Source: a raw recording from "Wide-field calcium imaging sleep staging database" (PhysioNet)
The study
A collection of GCaMP recordings from 12 mice, imaged at 16.81 Hz, with each 10 s epoch scored by the authors as wake, NREM sleep, REM sleep or artefact. It pairs cortical calcium movies with sleep-stage labels.

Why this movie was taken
It is one minute of many recordings, picked by the record's compilers to hold a change of state if there was one, not for what it shows; it may be uneventful. Live widefield imaging of the whole dorsal cortex of mouse Ms5; single cells are not resolved. Authors' scores: 0-20 s awake, 20-30 s NREM sleep, 30-60 s awake. No stimulus is stated. Grey shows the calcium signal relative to baseline: mid-grey baseline, white +1.1%, black -1.1%; outside the brain is black. Front appears to be up. The 504 frames cover 0-60 s, about 0.12 s each, every one the mean of 2 camera frames, enlarged 4-fold. One contrast is used throughout. The whole-brain mean appears to have been removed, so shared slow waves are hidden and regions can look opposed. Scale and exact GCaMP line are not given.

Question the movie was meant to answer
How is calcium activity distributed over the dorsal cortex from moment to moment, and does its pattern differ between epochs scored as wake and as NREM sleep?

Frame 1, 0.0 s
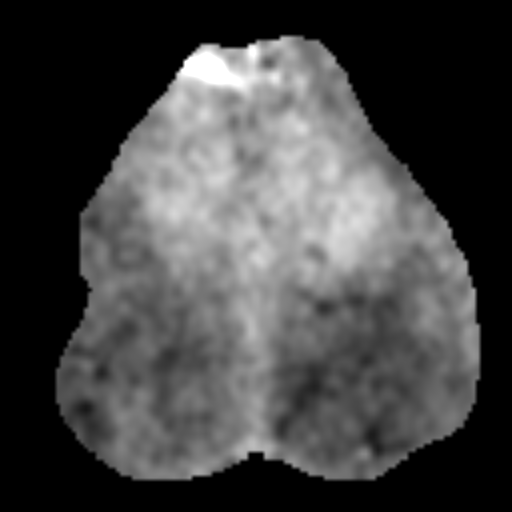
The dorsal cortex of mouse Ms5 lies in view as two hemispheres, with frontal and motor areas toward the nose, somatosensory areas behind and to the sides, and retrosplenial and visual areas at the back. GCaMP brightens when calcium enters active cells, so each point pools the activity of many cells, probably mostly neurons, and lags their spiking. Long-range cortical connections, the callosum and thalamic loops couple these areas. In other work, neuromodulators in wake keep cortex relatively desynchronised, whereas in NREM sleep neurons alternate between active and silent states as slow waves. The recording tests whether regional patterns differ between these states, although removing the brain-wide mean hides shared waves.

In this epoch, scored awake, frontal and sensorimotor cortex sits above baseline in both hemispheres, strongest in a lateral patch on the right, while posterior cortex, probably visual, parietal and retrosplenial, sits below it. This is a relative front-to-back split: posterior neurons need not be silent. Movement or whisking could drive the sensorimotor side, but no behaviour is shown. The saturated patch at the left front edge, possibly olfactory bulb or frontal pole, has no match on the right, so motion or blood-related signal is as plausible as neural activity there.

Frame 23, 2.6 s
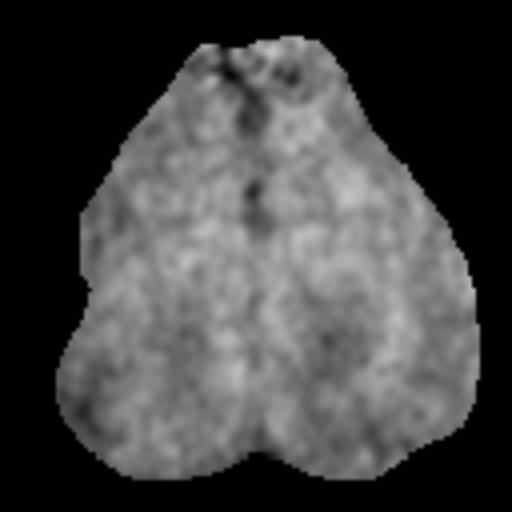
The cortex loses most of its front-to-back imbalance within this awake epoch, but in steps. The sensorimotor lead falls from about 0.9% to below 0.2% by 1.3 s, returns briefly at 1.4 s, is almost gone at 1.7-1.9 s, recovers weakly at 2.0-2.4 s and is nearly level by 2.6 s, when mainly a faint low remains in right parietal or medial visual cortex, partly rimmed by higher signal. Sensorimotor populations probably stopped leading posterior ones, perhaps as a brief movement or arousal drive waned. With the brain-wide mean removed, this shows the areas becoming more alike, not cortex becoming quieter.

The midline, where the superior sagittal sinus lies, darkens first at the front, forms a line between the hemispheres at 1.8 s, breaks up, and darkens along its whole length for a single frame at 2.5 s. Such a flicker is fast for blood volume; slight brain motion, or a cortex-wide calcium pulse hidden by mean removal, explains it better than midline neurons falling silent. The left frontal patch reverses from saturated to dark by 1.8 s, favouring a non-neural origin there. Branching dark lines over right posterior cortex at 0.5-1.3 s look like vessels, so blood probably contributed to the earlier posterior low too.

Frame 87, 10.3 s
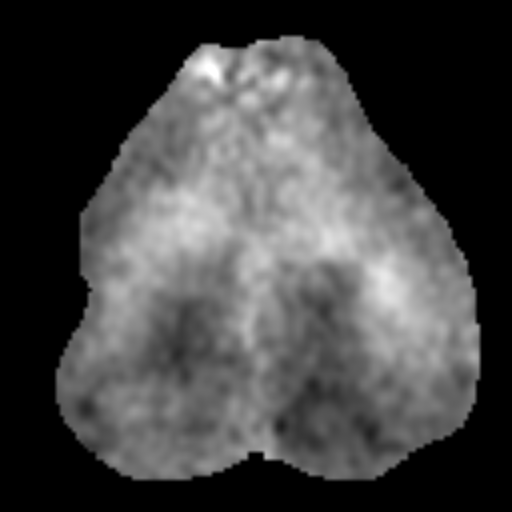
The awake cortex strengthens and weakens its front-to-back split several times, so this looks like a recurring network pattern rather than one fading event. Sensorimotor cortex rises relative to posterior cortex from 3.9 s, most strongly at 4.2-4.4 s (about 0.7%), and again at 6.2-6.4 s. The contrast weakens by 7.3-7.8 s, rebuilds from 8.4 s, and by 10.3 s forms an arch of high signal around a parietal and medial visual low in each hemisphere. Callosal links and shared thalamic or arousal input probably hold the two sides together, though the right low reaches further back. The strongest right-hand activity lies further back at 10.3 s than at 6.4 s, so different somatosensory populations may lead each time.

The brighter posterior midline is a narrow strip over the sagittal sinus; retrosplenial cortex just beside it stays slightly low on the left and clearly low on the right at 10.3 s, so it probably shares the posterior low. The forked vessel at 5.1-7.8 s shows that blood still contributes, and the adjoining dark and bright spots at the left front at 7.8 s favour motion there.

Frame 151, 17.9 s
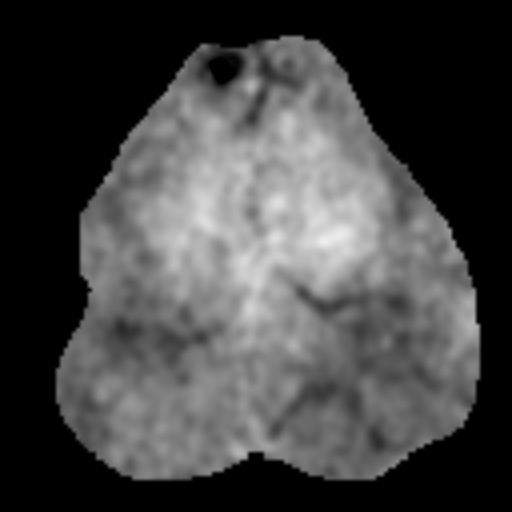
The awake cortex lets the front-to-back split go, briefly reverses it, then builds a different one. At 11.6 s medial frontal and lateral somatosensory populations still lead a posterior low. By 13.6 s mainly a central high remains. At 14.1-14.7 s frontal cortex slips to or below baseline, most on the left, while left parietal and visual areas rise, so posterior cortex leads by about 0.2-0.3%. The areas are nearly level at 15.4 s. Right sensorimotor cortex then rises first, from about 15.8 s and clearly by 16.6 s, and by 17.9 s motor and medial somatosensory areas are high on both sides, perhaps recruited through callosal or shared thalamic input.

The right lateral somatosensory patch, probably barrel or trunk cortex, has gone from above baseline to below it, while visual cortex has moved closer to baseline. This weakens my idea of one recurring pattern: sensorimotor subregions can separate, perhaps as behaviour or arousal changes. The whole interval is scored awake, so neither the brief reversal nor the rebuilding is evidence of sleep onset.

Dark vessel-like branches cross the new posterior lows in both hemispheres, so increased blood volume probably contributes to them.

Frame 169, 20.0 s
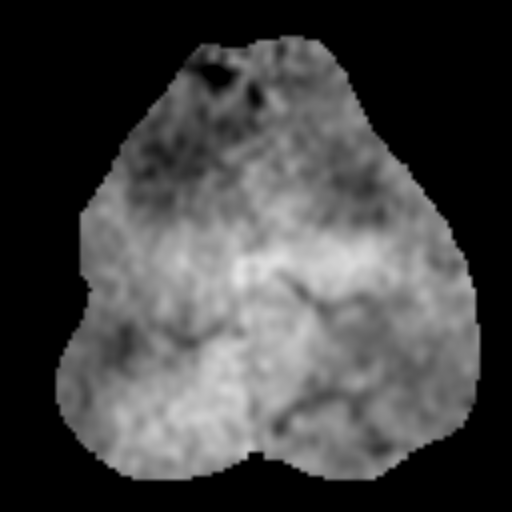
Motor cortex abruptly loses its lead at the end of this awake epoch. Posterior lateral populations, probably barrel, parietal and lateral visual cortex, first fall relative to the rest on both sides, forming broad lows by 18.6-19.7 s. The frontal lead then softens, and left medial visual cortex rises from about 19.3 s. Between 19.7 and 20.0 s, frontal and lateral motor areas drop below baseline, more on the left, while the posterior lows fade and medial somatosensory, retrosplenial and left visual areas stand high.

Such a bilateral change within about 0.35 s is faster than blood flow usually shifts, so neural activity probably dominates. The lows also spread beyond the vessels and fade while the vessels stay visible, so my earlier emphasis on blood was probably too strong.

In other work, NREM slow waves often travel from front to back; a frontal silent phase could look like this, as could a lapse in motor drive. Because the mean is removed, some of the posterior rise may only mirror the frontal fall. NREM scoring begins here, but 10 s scores can't time the transition.

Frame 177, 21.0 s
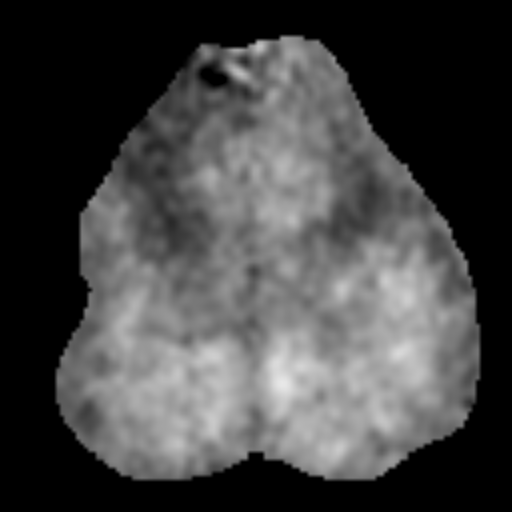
Frontal cortex begins the NREM-scored epoch by splitting: medial motor populations recover while lateral ones stay low. The frontal low deepens until about 20.4 s, mainly on the left, then weakens and nearly vanishes on the right by 20.6 s. By 21.0 s medial motor cortex is above baseline on both sides, between lateral lows that now reach further back, probably into anterior somatosensory cortex.

The medial somatosensory lead fades meanwhile. On the right, the peak moves laterally and backward, probably toward barrel cortex, while retrosplenial or medial visual cortex beside the midline brightens from 20.9 s.

This backward drift would fit activity passing between connected areas. However, the left low persists for about a second, whereas slow waves in other work usually cross mouse cortex in a fraction of that, so this weakens my suggestion of a single frontal silent phase. Several overlapping waves, or a slower shift in arousal, are possible; mean removal prevents choosing. The vessel shadows also fade, so blood or slight motion still contributes locally.

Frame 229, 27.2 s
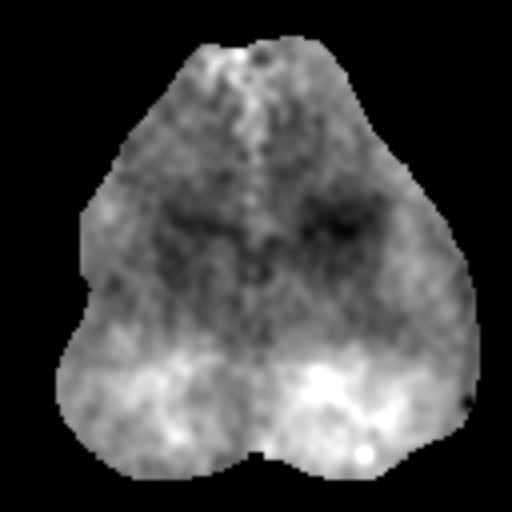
Posterior cortex leads sensorimotor cortex almost throughout this NREM-scored stretch, reversing the commonest awake split, and the lead passes abruptly from parietal and barrel areas to visual cortex. Lateral parietal and barrel populations stand highest from about 21 to 25 s, most on the right, while visual cortex drifts back toward baseline and lateral motor populations fall on both sides by 23.0 s. The split nearly vanishes at about 25.0 s. Within the next 0.25 s visual cortex jumps on both sides, first most on the left, as motor and probable forelimb somatosensory cortex drop together. This eases by 26.0 s and returns at about 26.6 s, when visual cortex exceeds 1% on both sides; by 27.2 s the right lead is the larger.

Such a fast paired switch favours neural activity, probably shared through callosal or thalamic links. Weaker motor and arousal drive during sleep could hold the longer-lasting reversal, while pulses about a second apart riding on it could be local or unequal slow waves. Mean removal exaggerates the opposition, and one short epoch can't establish a sleep pattern.

The left frontal patch stays saturated from about 22 to 25.8 s and sends only a thin extension across the midline, and the anterior midline brightens by 27 s; blood or motion remains likelier there.

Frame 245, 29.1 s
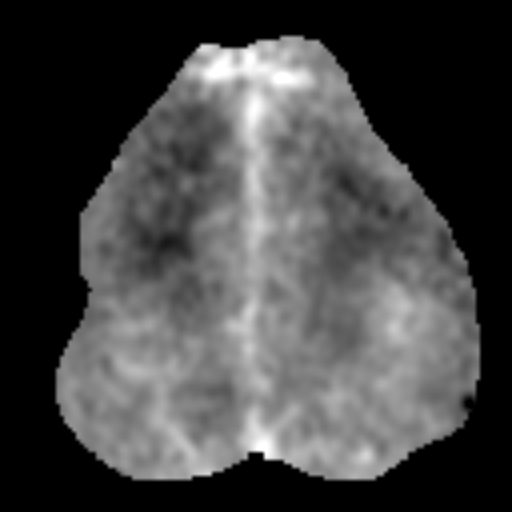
The posterior-over-sensorimotor split reaches its strongest point on both sides, then weakens unevenly, still within the NREM-scored epoch. From 27.2 to 27.7 s the sensorimotor low deepens and spreads forward into medial motor cortex while visual populations stand about 1% above baseline. Visual cortex loses over half of that by 28.6 s, rebounds slightly at 28.7-28.9 s, and by 29.1 s is only a little above baseline, leaving weaker lateral motor and somatosensory lows. Retrosplenial cortex dips briefly beside the midline at 28.5 s.

This peak comes about a second after the previous visual one, so it looks like another pulse on a posterior lead that has already lasted seconds, paired probably by callosal or thalamic coupling. The visual peak stays in place and the low grows forward, so this does not look like one front-to-back wave.

The sagittal sinus is already brightening as the split peaks and stays bright as it weakens, when a left posterior vessel brightens too. Blood volume may be falling, or cortex-wide calcium may be dropping: removing the mean would make weakly responding vessels look bright. A shared silent phase could therefore be hidden here, but this is a guess.

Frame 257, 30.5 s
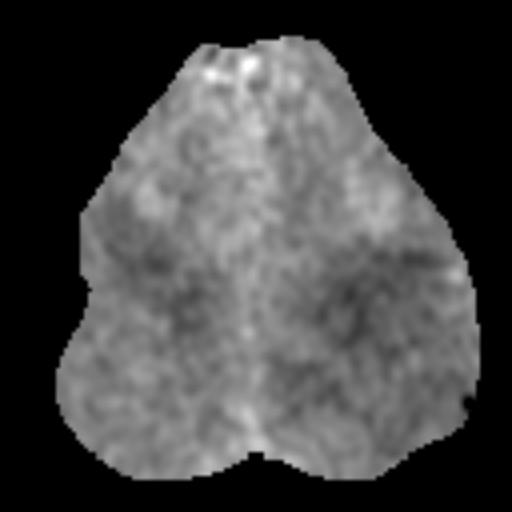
Cortex reverses the NREM-epoch arrangement as the score returns to awake: anterior sensorimotor populations regain activity relative to posterior ones. Frontal motor lows weaken on both sides from 29.3 to 29.8 s, while the lowest zone shifts back into somatosensory and parietal cortex. By 30.1 s the left visual lead lingers. By 30.5 s it too has faded, paired anterior lateral patches, probably forelimb or orofacial sensorimotor cortex, stand above baseline, and the posterior low spreads into right visual cortex, staying smaller on the left.

Returning arousal or a small movement could drive the paired patches through thalamic and callosal links. The low's backward shift over about a second could instead be regions recovering in sequence, and seems slow for a single slow wave. The change starts before 30 s, but 10 s scores can't time an awakening.

The sagittal sinus line loses contrast, which fits cortex-wide calcium rising again, though returning blood volume or motion would look similar.

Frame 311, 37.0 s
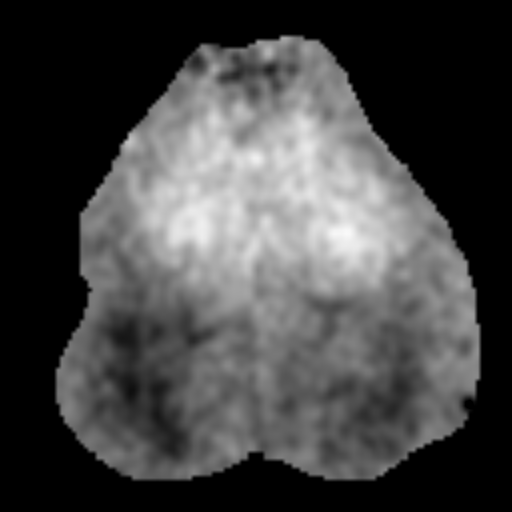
The cortex restores its strong awake sensorimotor-over-posterior split, but only several seconds into this awake-scored epoch. Until then the anterior lead is weak, mostly 0.2-0.4%, with somatosensory and parietal lows deepening on both sides by 31.6 s. Left medial sensorimotor cortex leads briefly at 32.7 s, and the areas are nearly level around 33-34 s. Motor and medial somatosensory populations rise from about 35.0 s, together by 35.9 s and much more by 37.0 s, with paired peaks probably in limb cortex, while lateral visual and neighbouring posterior areas fall, most on the left.

This arrangement resembles the one at 17.9 s, which supports a recurring wake pattern. Limb movement or an arousal surge could drive it through thalamic and callosal links, but no behaviour is shown. The reversal I noted at 30.5 s held, though weakly and with its anterior patches fading; the weak interval could be quiet wake or lingering drowsiness.

Vessel-like branches at 31.6-32.7 s and streaks in the left low suggest blood deepens these lows, and mean removal exaggerates the opposition.

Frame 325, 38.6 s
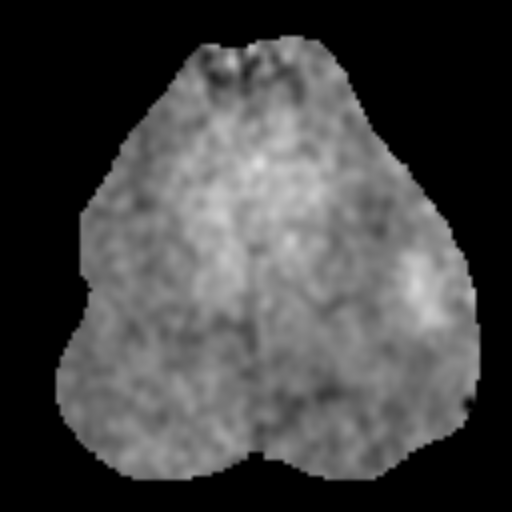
The awake cortex lets its sensorimotor-over-posterior split go in steps, with one rebound. Paired limb-area peaks soften by 37.2 s, and by 37.6 s motor populations have lost most of their lead, leaving a right somatosensory focus. Sensorimotor cortex rises again by 37.8 s, but broadly, without the sharp limb peaks. Lateral visual lows persist on both sides at 38.1 s, then fade, and by 38.6 s only a weak medial sensorimotor high remains.

Fall and recovery within about half a second suggest separate bursts of shared thalamic or callosal drive, perhaps during movement, rather than one sustained arousal surge. The left posterior low also eases between 37.0 and 37.2 s, so I probably overstated blood there.

Right lateral cortex, probably barrel, secondary somatosensory or auditory, rises as the rebound begins, from about 37.7 s, and stands out as a focus by 38.5 s once its surroundings have fallen; the left shows only a faint rise near 37.9 s. One-sided whisker or sound input could recruit it, but neither is recorded; a purely shared arousal drive fits less well.

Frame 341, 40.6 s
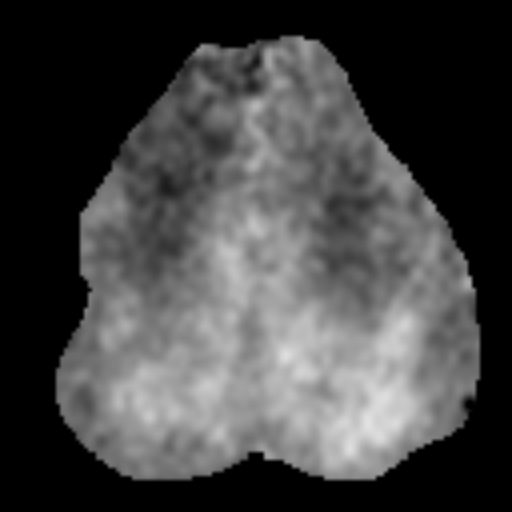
The awake-scored cortex passes through a lateral-over-medial pattern and then flips abruptly to posterior-over-sensorimotor. The right lateral activity spreads forward and toward the midline by 39.0 s, and by 39.2 s anterior lateral sensorimotor populations lead on both sides. The right focus, probably barrel cortex, nevertheless stays well above its left counterpart until about 40.3 s, so one-sided input or local circuitry still fits that part, while the anterior pairing suggests shared drive. The areas are nearly level at 39.6 s apart from this focus, then the lateral lead returns by 40.2 s, with paired lows in probably retrosplenial and parietal cortex.

Within about 0.4 s those medial areas and visual cortex rise, while lateral motor and somatosensory areas fall on both sides, the right lateral focus included. Such speed favours neural activity, probably paired by callosal or thalamic coupling. The pattern resembles the one at 27 s, so it is not specific to NREM-scored time; a brief drowsy episode or quiet wake could produce it.

The sagittal sinus stands bright from 39.0 to 40.2 s, then dims at the flip. A hidden cortex-wide calcium fall and rebound would fit, but blood or motion could too.

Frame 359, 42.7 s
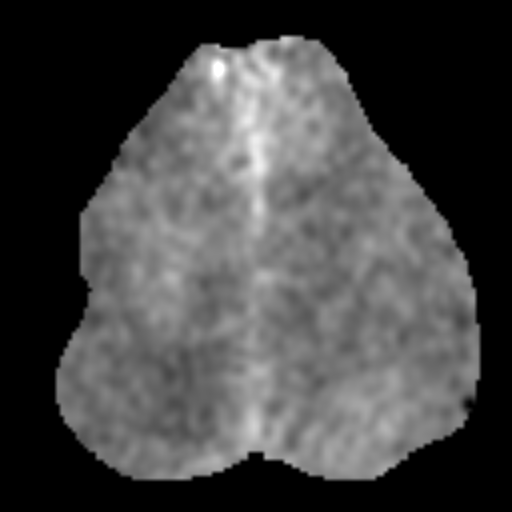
The awake-scored cortex repeats the posterior-over-sensorimotor split in two further, weaker pulses, then levels out. Visual and medial areas lose most of their lead by 40.9 s, although a right sensorimotor low persists. By 41.2-41.3 s motor and anterior somatosensory populations drop on both sides while posterior cortex leads, most on the right. The sensorimotor lows ease by 41.7 s, more on the left, then deepen on both sides again at 42.1-42.2 s. These returns suggest repeated pulses of shared thalamic or callosal drive, while right visual cortex holds a steadier lead of about 0.5% until 42.3 s with little match on the left.

Between 41.5 and 42.0 s patches in probable hindlimb, trunk or parietal cortex rise on both sides, standing out most on the left, where visual cortex is near baseline. By 42.7 s the areas are nearly level, with left medial visual cortex slightly below the right, so the hemispheres needn't recover together.

The sagittal sinus is bright during the split at 41.3 s and along most of its length at 42.7 s, so I tied its contrast too closely to the flip. Slow blood-volume change or a hidden cortex-wide calcium fall could explain it; the saturated left frontal spot still suggests blood or motion.

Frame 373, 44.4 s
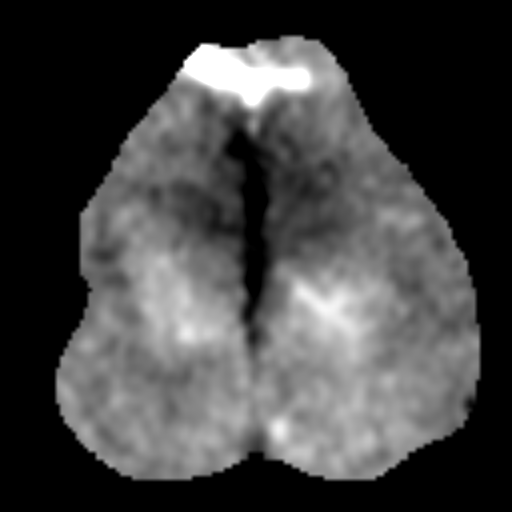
Paired populations on either side of the midline, probably in hindlimb or trunk somatosensory and adjoining parietal cortex, switch on abruptly in this awake-scored epoch. They are near baseline at 43.3 s, stand far above it by 43.5 s and stay high until 44.0 s, reaching about 1% on the left and less on the right. A rise within about 0.2 s fits neural calcium better than blood; a startle-like movement, body touch or arousal surge could drive both sides through thalamic and callosal links, but no behaviour is shown. Motor cortex falls relative to them in the same step, first laterally and then closer to the midline.

The sagittal sinus flickers dark at the burst's onset, recovers, and darkens strongly from 44.0 s as the frontal saturation crosses the midline, perhaps along veins near the olfactory bulb. The left patch fades by 44.4 s, while the right becomes a sharp, vessel-like fork. Brain motion starting with the burst probably contributes to both, although a hidden cortex-wide calcium rise could also make the sinus look dark. In other work calcium-insensitive GFP also changed by about 1% at locomotion onset as vessels changed calibre (PMC12119086), so speed, not size, is the better evidence for calcium here.

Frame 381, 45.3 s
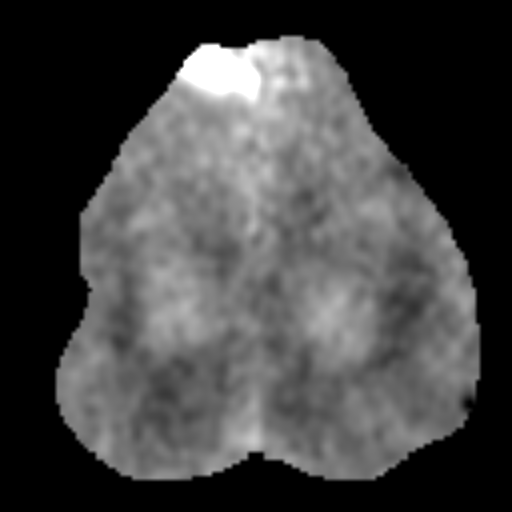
The paired medial somatosensory and parietal populations stay active as the surrounding disturbance clears, then fade over about 0.8 s. The left patch is brighter again at 44.5 s, at about 1.1%, and the right-hand fork has smoothed into a broad focus, so the left fade I reported at 44.4 s was only a brief dip, probably brain motion. Both patches then weaken gradually, as expected if firing stops and calcium is cleared, though weaker continuing drive would look similar. Callosal or shared thalamic input probably keeps the sides together.

Medial motor cortex returns close to baseline between 44.5 and 44.7 s, as the sagittal sinus loses about half of its darkness; the rest clears more slowly, from front to back, by about 45.2 s. The shared sudden step favours the brain settling after movement, so part of the motor low was probably not neural, while the slower remainder could be blood volume or a hidden cortex-wide calcium rise subsiding.

By 45.3 s lateral somatosensory cortex, probably barrel, is relatively low, most on the right, and medial visual areas dip on both sides, leaving a weak limb or trunk lead.

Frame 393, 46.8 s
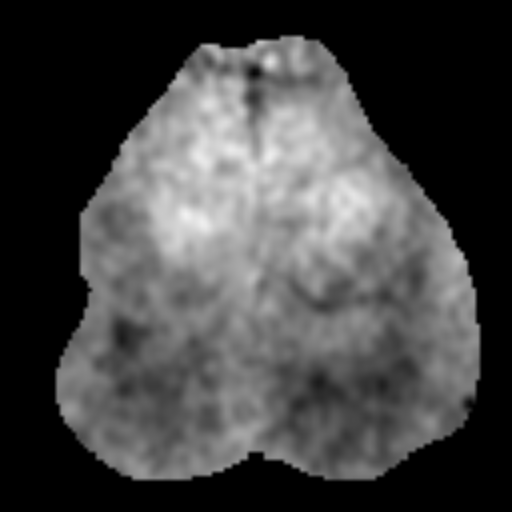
The awake cortex hands its lead forward, from medial somatosensory and parietal populations to motor and anterior sensorimotor ones, rebuilding the front-to-back split. The earlier pair of patches blends into its surroundings by 46.0 s. Meanwhile right lateral cortex, probably barrel, falls until about 45.8-46.0 s, more than its left counterpart, then partly recovers. Anterior lateral populations, probably forelimb or orofacial, emerge on the right at 45.8 s and on both sides by 46.3 s, and by 46.8 s the high covers most motor cortex while visual areas stay low.

This gradual build over about a second resembles the split at 37.0 s. Continuing movement or arousal could recruit these areas in sequence through corticocortical and thalamic links, but no behaviour is shown.

The sagittal sinus brightens by 45.6 s, then darkens at its front by 46.8 s as the left frontal saturation vanishes. A dark, vessel-like line also crosses right parietal cortex from 46.3 s, so blood or motion probably contributes to the posterior low.

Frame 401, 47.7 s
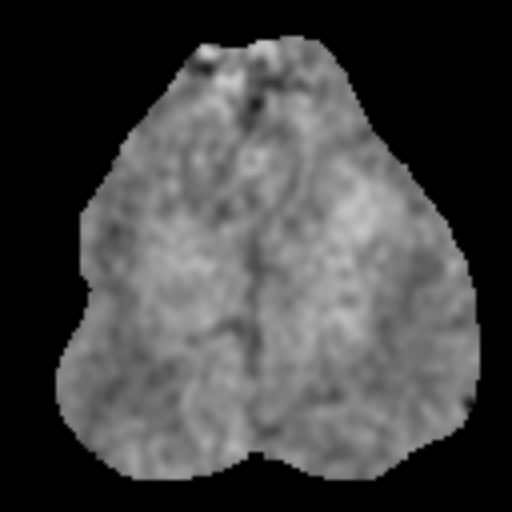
The awake cortex recruits paired medial somatosensory and parietal populations again, about 3.5 s after their first burst. The motor lead is already softening at 46.9 s. By 47.1 s the paired hindlimb or trunk areas and adjoining parietal cortex stand far above baseline, stronger on the left, while motor cortex loses its lead and the posterior visual lows weaken. A rise within about 0.2 s fits neural calcium, and its return in the same places supports a recurring somatosensory event, perhaps a repeated body movement or arousal pulse sent to both sides through thalamic and callosal links. No behaviour is shown.

This burst fades mostly by 47.6 s, faster than the first, leaving a weak right forelimb-area lead at 47.7 s. The sagittal sinus darkens as the patches appear and remains partly dark as they fade, so brain motion, blood or a hidden cortex-wide calcium rise may accompany the burst. The dark vessel across right parietal cortex was there beforehand and persists, so it probably makes one active right area look divided.

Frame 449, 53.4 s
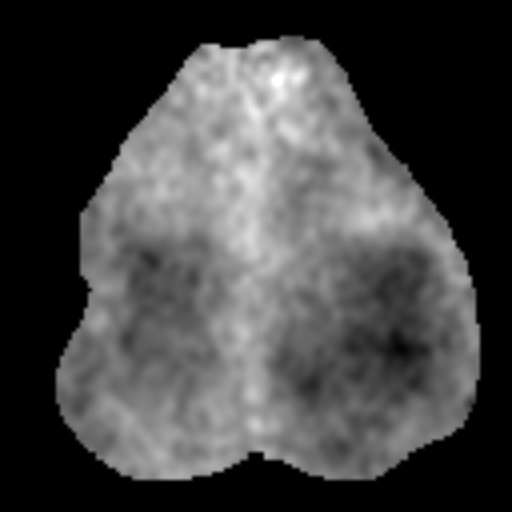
The awake cortex returns to its sensorimotor-over-posterior split, loses it, briefly reverses it, and rebuilds it with a much deeper right-hand low. By 48.7 s anterior lateral populations, probably forelimb or orofacial, lead on both sides, while parietal and barrel areas, including parts of the recent burst, fall relatively low. Medial motor cortex joins by 50.6 s. The split is mostly gone by 51.5 s. At 52.1 s visual cortex leads on both sides as medial motor cortex and the sagittal sinus drop together for about one frame, and the probable hindlimb or trunk areas jump from low to slightly high, most on the left. This resembles a small version of the event at 43.5-44.5 s; the dark sinus means motion probably contributes.

By 53.4 s the anterior lead is back, with a deep low across right barrel, parietal and probably lateral visual cortex. Movement or arousal could drive each episode through thalamic and callosal links, but no behaviour is shown; the unequal lows suggest that local circuits also shape the response.

A dark vessel crosses the right low at 49.6-50.6 s but isn't distinct at 53.4 s, so vessel absorption alone explains the later low poorly. The sagittal sinus has turned bright by 52.5-53.4 s, which could reflect blood, motion or a hidden cortex-wide calcium fall.

